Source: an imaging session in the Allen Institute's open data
# Many parvalbumin interneurons respond less to uniform motion than to conflicting motion

A high-contrast grating that fills the screen might seem a strong stimulus for visual cortex. In this mouse, a two-minute run of such gratings held the parvalbumin (PV) interneurons of primary visual cortex at 57% of their level on an empty grey screen. Moving dots drove the same cells to more than twice that grey-screen level. Among full-screen dot displays, the most orderly was the weakest for many cells. They responded less when every dot moved the same way, and recovered when one small patch moved against the rest.

Half of the recorded PV cells preferred partly disordered motion to uniform motion, and they fluctuated together even when the screen was blank. A smaller set preferred uniform motion and largely went its own way. The animal ran almost without pause, so all of this describes inhibitory cells in the cortex of a running mouse.

## The cells and the experiment

PV cells are fast-spiking inhibitory neurons, most of which contact the cell bodies of nearby pyramidal cells and are excited by those cells in return. Other work shows that their summed activity closely tracks that of the local pyramidal population (Dipoppa et al., 2018). They are themselves inhibited by somatostatin interneurons (Pfeffer et al., 2013). A PV cell therefore reports roughly how busy its neighbourhood is, less the inhibition it receives.

In this Allen Institute OpenScope session, a five-month-old male mouse expressed the calcium indicator GCaMP6s in PV cells. Four areas were imaged together, each at two depths between 144 and 289 µm, mostly layer 2/3. Counting cells seen at both depths only once, there were 77 active cells: 23 in primary visual cortex (V1), 19 in the lateromedial area (LM), 27 in the rostrolateral area (RL) and 8 in the posteromedial area (PM), too few to describe separately.

The mouse had no task. Over 69 minutes it was moving 97% of the time, averaged 30 cm/s and covered 1.2 km. It saw small grating patches that mapped receptive fields, then two minutes each of full-screen drifting gratings, grey and black. The gratings came as 80 one-second presentations in eight directions, half a second apart. Then came 2,024 trials of bright dots on black, with the same timing. The dots filled the screen, or only a small central disc, or both with different directions in disc and surround. Coherence, the share of dots moving together, was 0, 60 or 100%.

Receptive fields were reproducible in 57 cells. They lay a median 6° from the screen centre in V1, 17° in LM and 34° in RL. V1 thus looked at the disc, LM at its border and beyond, and RL mostly at the surround.

Below, a cell's signal is its fluorescence above that of the surrounding tissue, and the size of the percentages depends on that subtraction. A "response" to dots is the rise in this signal over the one-second trial, as a percentage of the cell's average signal. Trials overlap in their decay, so an undriven cell falls, and differences between responses mean more than ratios.

## 1. Gratings hold V1 cells below rest, while dots drive them continuously

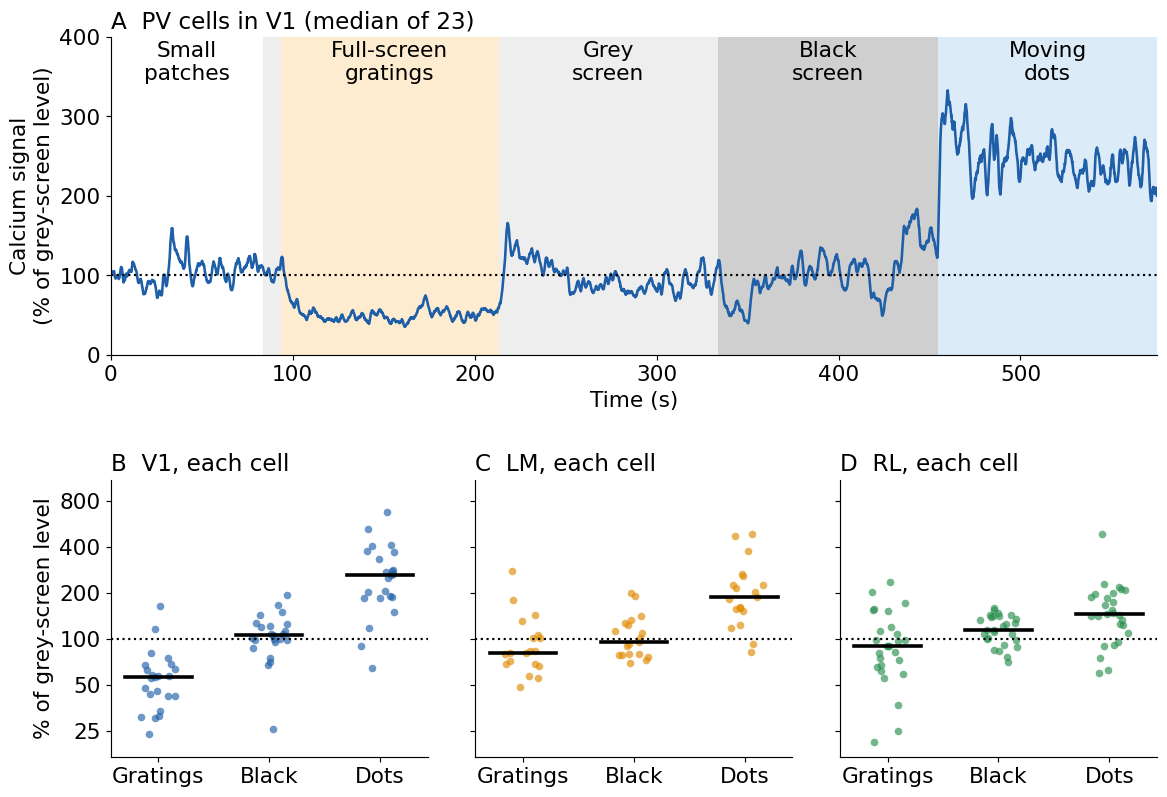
During full-screen gratings, 21 of 23 V1 cells sat below their grey-screen level, at a median of 57% (panels A and B). The population sank with a time constant of about 5 seconds. When the gratings ended it overshot to 169% within 5 seconds. The cells could see the pattern: a small patch of the same grating in the receptive field raised them by 16% of the grey-screen level. Full-screen onsets gave only a brief 3% blip on top of the lowered baseline.

The mouse ran faster during gratings, but at matched speeds V1 still sat at 56%. The smaller drops in LM and RL (to 81% and 90%) mostly vanished at matched speeds (90% and 99%). Against a purely grating-specific reading, the switch to a black screen lowered V1 just as far, although only for about 20 seconds. Over its two minutes, black averaged 106% of grey. Gratings came in one block, so the suppression is a single episode.

In their first two minutes, dots raised V1 to 263% of the grey-screen level, LM to 188% and RL to 146%. V1 stayed near 200% for the rest of the 50 minutes. Only in V1 were dots exceptional: the stream of small patches had held LM and RL just as high (195% and 157%), while leaving V1 at its grey-screen level. Dots followed darkness and brightened the screen at each onset, which probably contributed.

This activity was dense. Full-screen dots excited 74 of 77 cells, and on a typical trial 79% of cells rose. The signal showed little sign of isolated bursts: the typical cell spent nine-tenths of the time between 39% below and 44% above its mean.

Surround suppression probably explains the weak response to each large grating. PV cells in V1 are known to prefer small gratings, whereas somatostatin cells tend to prefer large ones, especially during running (Dipoppa et al., 2018). Somatostatin cells could lower PV activity directly, and also by silencing the pyramidal cells that feed it. Large gratings are known to reduce both the excitation and the inhibition that a cortical neuron receives (Ozeki et al., 2009; modelled by Obeid and Miller, 2025). That this also explains the fall below rest is a guess. The fall built up over several gratings, lasted through the gaps and ended in an overshoot, which suggests a slower adaptation.

## 2. Half the cells respond less when all dots move together

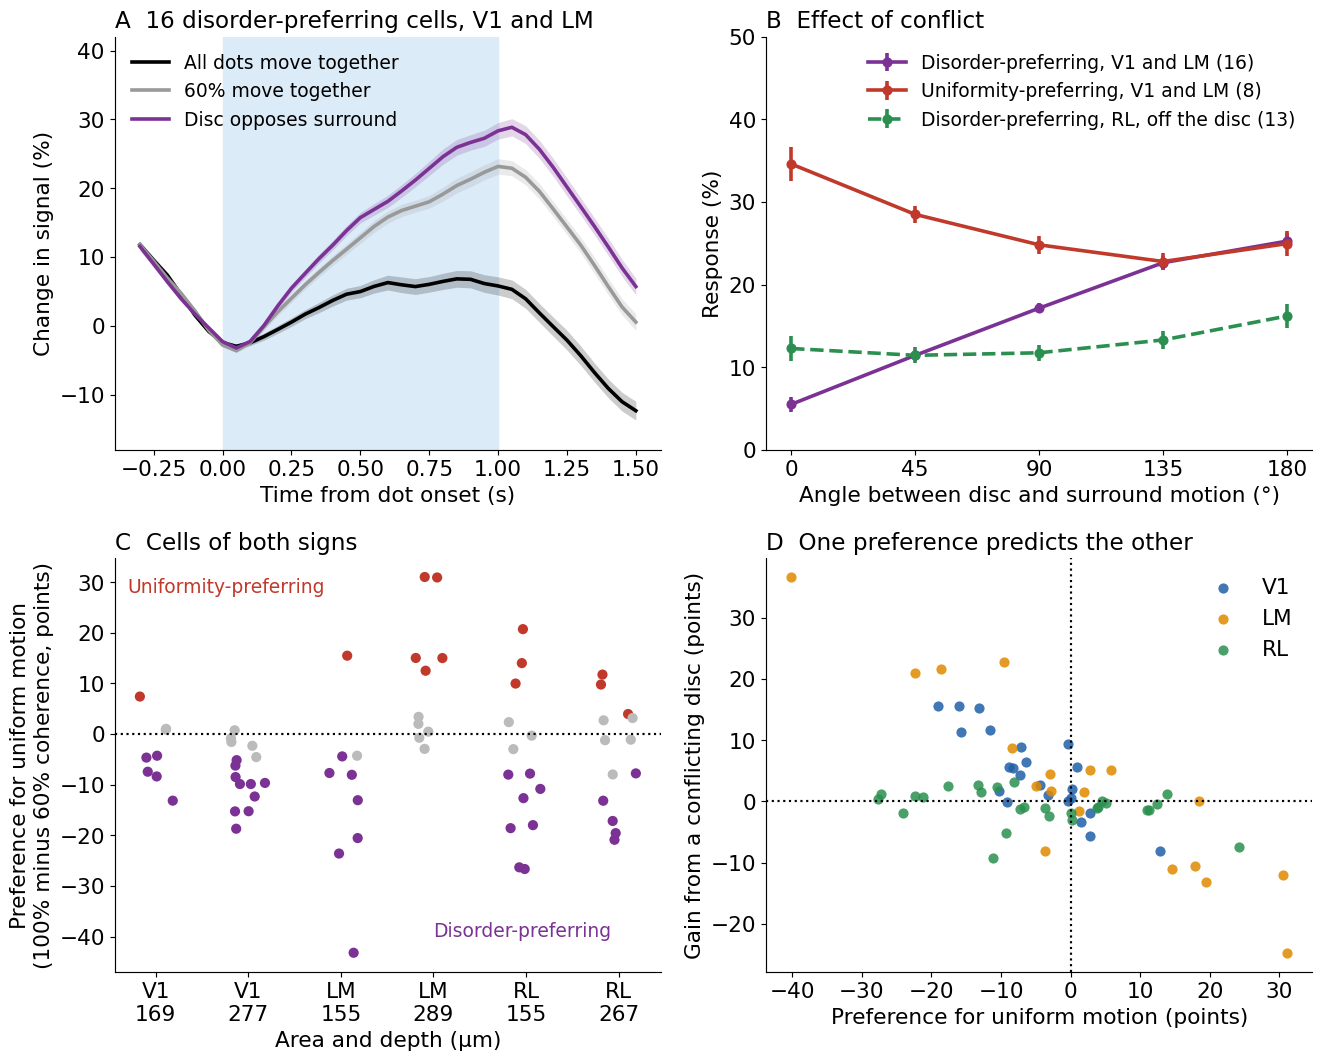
Raising full-screen coherence from 60% to 100% significantly weakened the response in 39 of 77 cells and strengthened it in 14 (panel C, which omits PM). These are called disorder-preferring and uniformity-preferring cells here, although they are the two ends of a continuous spread. Against wholly random motion, which was shown less often, the split was more even, at 29 and 19. Uniform motion still excited nearly every cell.

V1 was the most one-sided area, with 15 disorder-preferring cells against 1. Its mean response was 20% to random motion, 20% at 60% coherence and 13.5% at full coherence. The loss came only with the last step to complete order.

Each cell kept its preference, which correlated at 0.94 between the two halves of the dot trials. Allowing for running, pupil size and eye movements barely changed the counts (41 and 14). The V1 effect did depend on direction. The loss was 11 to 14 percentage points for three neighbouring directions, from downward to front-to-back, and 5 or less for the other five.

Imaging of excitatory neurons has found that activity across mouse visual areas tends to rise with coherence (Sit and Goard, 2020), so the sign here is unexpected. The displays differed between the studies, the incoherent dots here may have added flicker, and pyramidal cells were not recorded. One plausible mechanism is pooling. A PV cell sums pyramidal cells with many preferred directions. Mixed motion recruits all of them, whereas uniform motion recruits one subset, whose members also suppress one another.

## 3. A small conflicting patch restores the response in proportion to the conflict

Sixteen disorder-preferring cells in V1 and LM, identified on separate trials, responded by only 6% to a uniformly moving screen. When a fully coherent disc moved at 45°, 90°, 135° and 180° to a fully coherent surround, their response climbed to 12%, 17%, 23% and 25% (panels A and B). One opposing patch thus did at least as much as scrambling 40% of the dots across the whole screen, which gave 21%. Fifteen of the 16 cells gained. The effect was also plain without choosing cells: from uniform to opposed motion, all V1 cells together went from 13% to 20%, and all LM cells from 21% to 29%.

Conflict added little to motion that was already noisy. At 60% coherence, an opposing disc raised these disorder-preferring cells by only about 5 points, and left the V1 and LM averages almost unchanged.

With fully coherent dots, the cells were sensitive to the relation between the two motions. The 45° and 135° displays had the same border and the same set of directions, differently paired, yet the second gave a clearly larger response. The gain appeared for all four surround directions and in both halves of the dot trials. It became detectable about 0.2 seconds after onset, roughly 0.1 seconds after the response itself, as far as this slow indicator can resolve.

The effect was mostly local. Thirteen disorder-preferring RL cells, whose receptive fields lay away from the disc, changed only marginally, from 12% to 16%. RL as a whole did not change. A general startle at an odd display should have reached these cells too.

Release from direction-specific surround suppression would explain the graded recovery, and would tie it to the grating result. One observation argues against the simplest version. The disc alone was a weaker stimulus than the full screen for 70 of 77 cells, including 20 of the 23 in V1, so a surround of dots added drive on balance. Many receptive fields probably straddled the disc's border, and pooling of two directions inside the field remains a good alternative. Either way, these cells respond more where motion disagrees, as it does at the edge of a moving object.

## 4. A minority does the reverse, notably in deeper LM

Eight uniformity-preferring cells, seven in LM and one in V1, also identified on separate trials, responded by 6% to random motion, 21% at 60% coherence and 35% at full coherence. An opposing disc cut their response to 25% (panel B), mainly when the surround moved horizontally.

Across all 42 V1 and LM cells, the preference for uniform motion predicted the effect of a conflicting disc with a rank correlation of −0.81 (panel D). One property, sensitivity to agreement among nearby motions, seems to govern a cell's response to both scattered noise and a sharp border.

In LM this property changed with depth. At 155 µm, seven of nine cells preferred disorder and one preferred uniformity. At 289 µm, none of ten preferred disorder and five preferred uniformity (p = 0.003 for the depth difference). The two signs cancelled in the LM average. V1 and RL showed no such split, and it rests on one field of view per depth.

The minority probably draws on different inputs, perhaps ones that sum a single direction over a wide region. These cells did not favour large uniform patterns in general, since full-screen gratings left them at about 80% of their grey-screen level. It is only a guess that they form a distinct subtype.

## 5. The disorder-preferring cells act as a group, with or without a stimulus

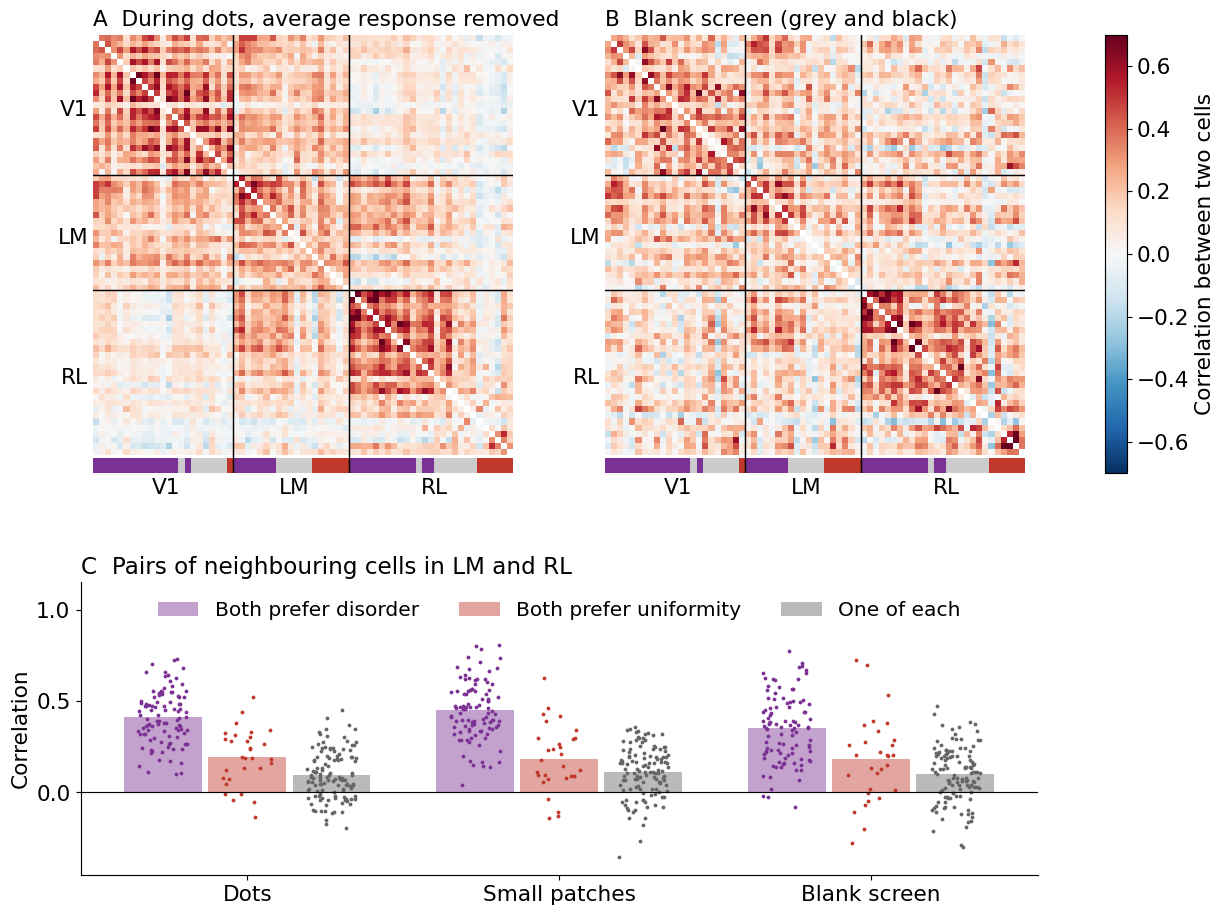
Around their average responses to dots, pairs of V1 cells fluctuated together with a mean correlation of 0.31. V1 and LM cells, which viewed neighbouring parts of the screen, correlated at 0.18. V1 and RL cells were nearly independent, at 0.04 (panel A, where purple marks disorder-preferring and red uniformity-preferring cells). Running, pupil size and eye movements accounted for almost none of this. On blank screens the last two values were closer (0.13 and 0.09), so part of the contrast may come from viewing the same dots.

Within LM and RL, motion preference marked out who fluctuated with whom (panel C). Two disorder-preferring cells in the same area correlated at 0.41, two uniformity-preferring cells at 0.19, and a mixed pair at 0.10. All three kinds of pair were about 200 to 220 µm apart across the cortical surface. Preference could even outweigh the border between areas: disorder-preferring cells in LM correlated with their counterparts in RL at 0.25, more than unlike neighbours did.

The grouping was present before any dots had been shown that day. On grey and black screens, the three kinds of pair correlated at 0.35, 0.18 and 0.10. The whole pattern of correlations within areas resembled the later pattern during dots (panel B; correlation 0.65, against at most 0.30 with cell identities shuffled). In LM the disorder-preferring cells were about twice as bright, but the grouping survived allowance for brightness, distance and receptive-field position. It was equally strong for pairs at different depths.

Spontaneous activity therefore already separates cells that will treat motion differently. Shared excitatory input is the likely reason. In V1, individual PV cells connect most strongly with pyramidal cells whose responses resemble their own (Znamenskiy et al., 2024). The disorder-preferring cells may sample one common pool of pyramidal cells, while the others sample more private ones. Electrical coupling among PV cells could contribute, and correlations cannot distinguish the two.

## 6. Front-to-back motion is favoured, most strongly in LM

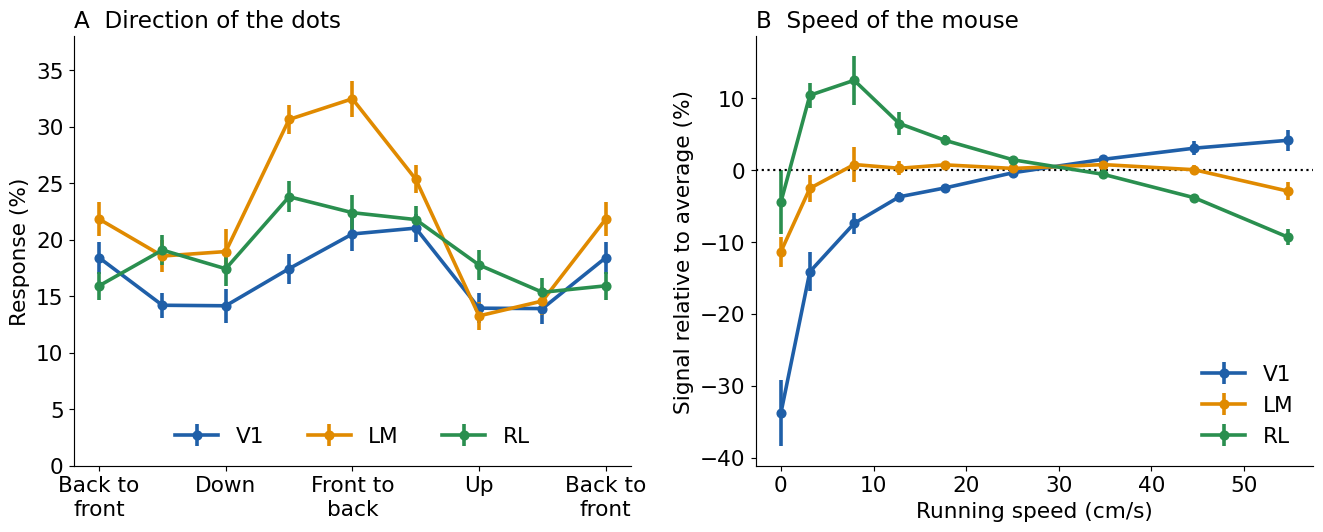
Direction significantly affected 70 of 77 cells, although the tuning was broad. Of these, 48 (69%) responded best to front-to-back motion (assuming the standard screen layout) or one of its two neighbouring diagonals, where chance would give 38%. LM responded by 33% to front-to-back motion, 22% to back-to-front and 13% to upward motion (panel A). RL had a shallower bias of the same kind. V1 favoured the horizontal axis more than either direction along it, with 21% and 18% against 14% for vertical motion.

The mouse reacted to direction too. It slowed by about 2 cm/s when the dots moved front to back or upward, and sped up by a similar amount when they moved back to front. This did not produce the neural bias, which held in 51 of 70 cells once behaviour was allowed for.

Front-to-back is the flow that forward running normally creates. Another class of interneurons, those expressing vasoactive intestinal peptide, favours the same direction in V1 at low contrast (Millman et al., 2020). The PV cells probably inherit their bias from the excitatory cells they pool. That it serves to damp self-generated flow is a guess, untestable in a mouse that hardly stood still.

## 7. Faster running raises V1 cells and lowers RL cells

The mouse stopped for more than a couple of seconds only six times, for 46 seconds in total. Each time the median cell dimmed, by 24 to 32%. During dots the drop was much the deepest in V1.

Within running, the areas parted (panel B). During dots, 16 of 23 V1 cells rose significantly with speed and 2 fell. In RL, 21 of 27 fell and 2 rose. Between 8 and 55 cm/s, V1 went from 7% below its average to 4% above, while RL went from about 12% above to 9% below. RL cells were thus most active at a slow walk. LM cells split evenly.

These relations were modest, with median correlations of +0.14 in V1 and −0.16 in RL. The RL relation was the sturdier. It persisted on grey and black screens and after allowing for pupil size and rapid eye movements. V1's relation was near zero during the small patches and reversed on the black screen, so it seemed to depend on what was being seen. Cells that were most sensitive to slow shifts of focus were no more tied to speed in either direction, which argues against brain movement as the cause.

Running is known to affect V1 PV cells with either sign (Dipoppa et al., 2018). Here the sign also depended on area. In V1, speed probably scales visual drive. RL borders somatosensory cortex, and its cells may follow the whisker or postural movements that accompany slowing, which were not measured.

## What this adds up to

In this one running mouse, a screen of moving dots excited nearly every PV cell, and agreement among the dots adjusted how strongly. Most cells that cared about coherence responded less to perfectly uniform motion. For those facing the disc, either scattered noise or a local conflict restored the response, and both together added little more. These cells formed a group that was already visible in spontaneous activity, alongside a loosely coupled minority with the opposite preference. Calcium is a slow and indirect measure of fast-spiking cells, so the percentages are not firing rates. Whether the extra PV activity at a motion border merely matches extra excitation there, or reshapes it, would take a recording of pyramidal cells alongside these.

## References

Dipoppa et al. (2018), Neuron. Millman et al. (2020), eLife. Obeid and Miller (2025), eNeuro. Ozeki et al. (2009), as described by Obeid and Miller. Pfeffer et al. (2013), Nature Neuroscience, as described by Dipoppa et al. Sit and Goard (2020), Nature Communications. Znamenskiy et al. (2024), Neuron.

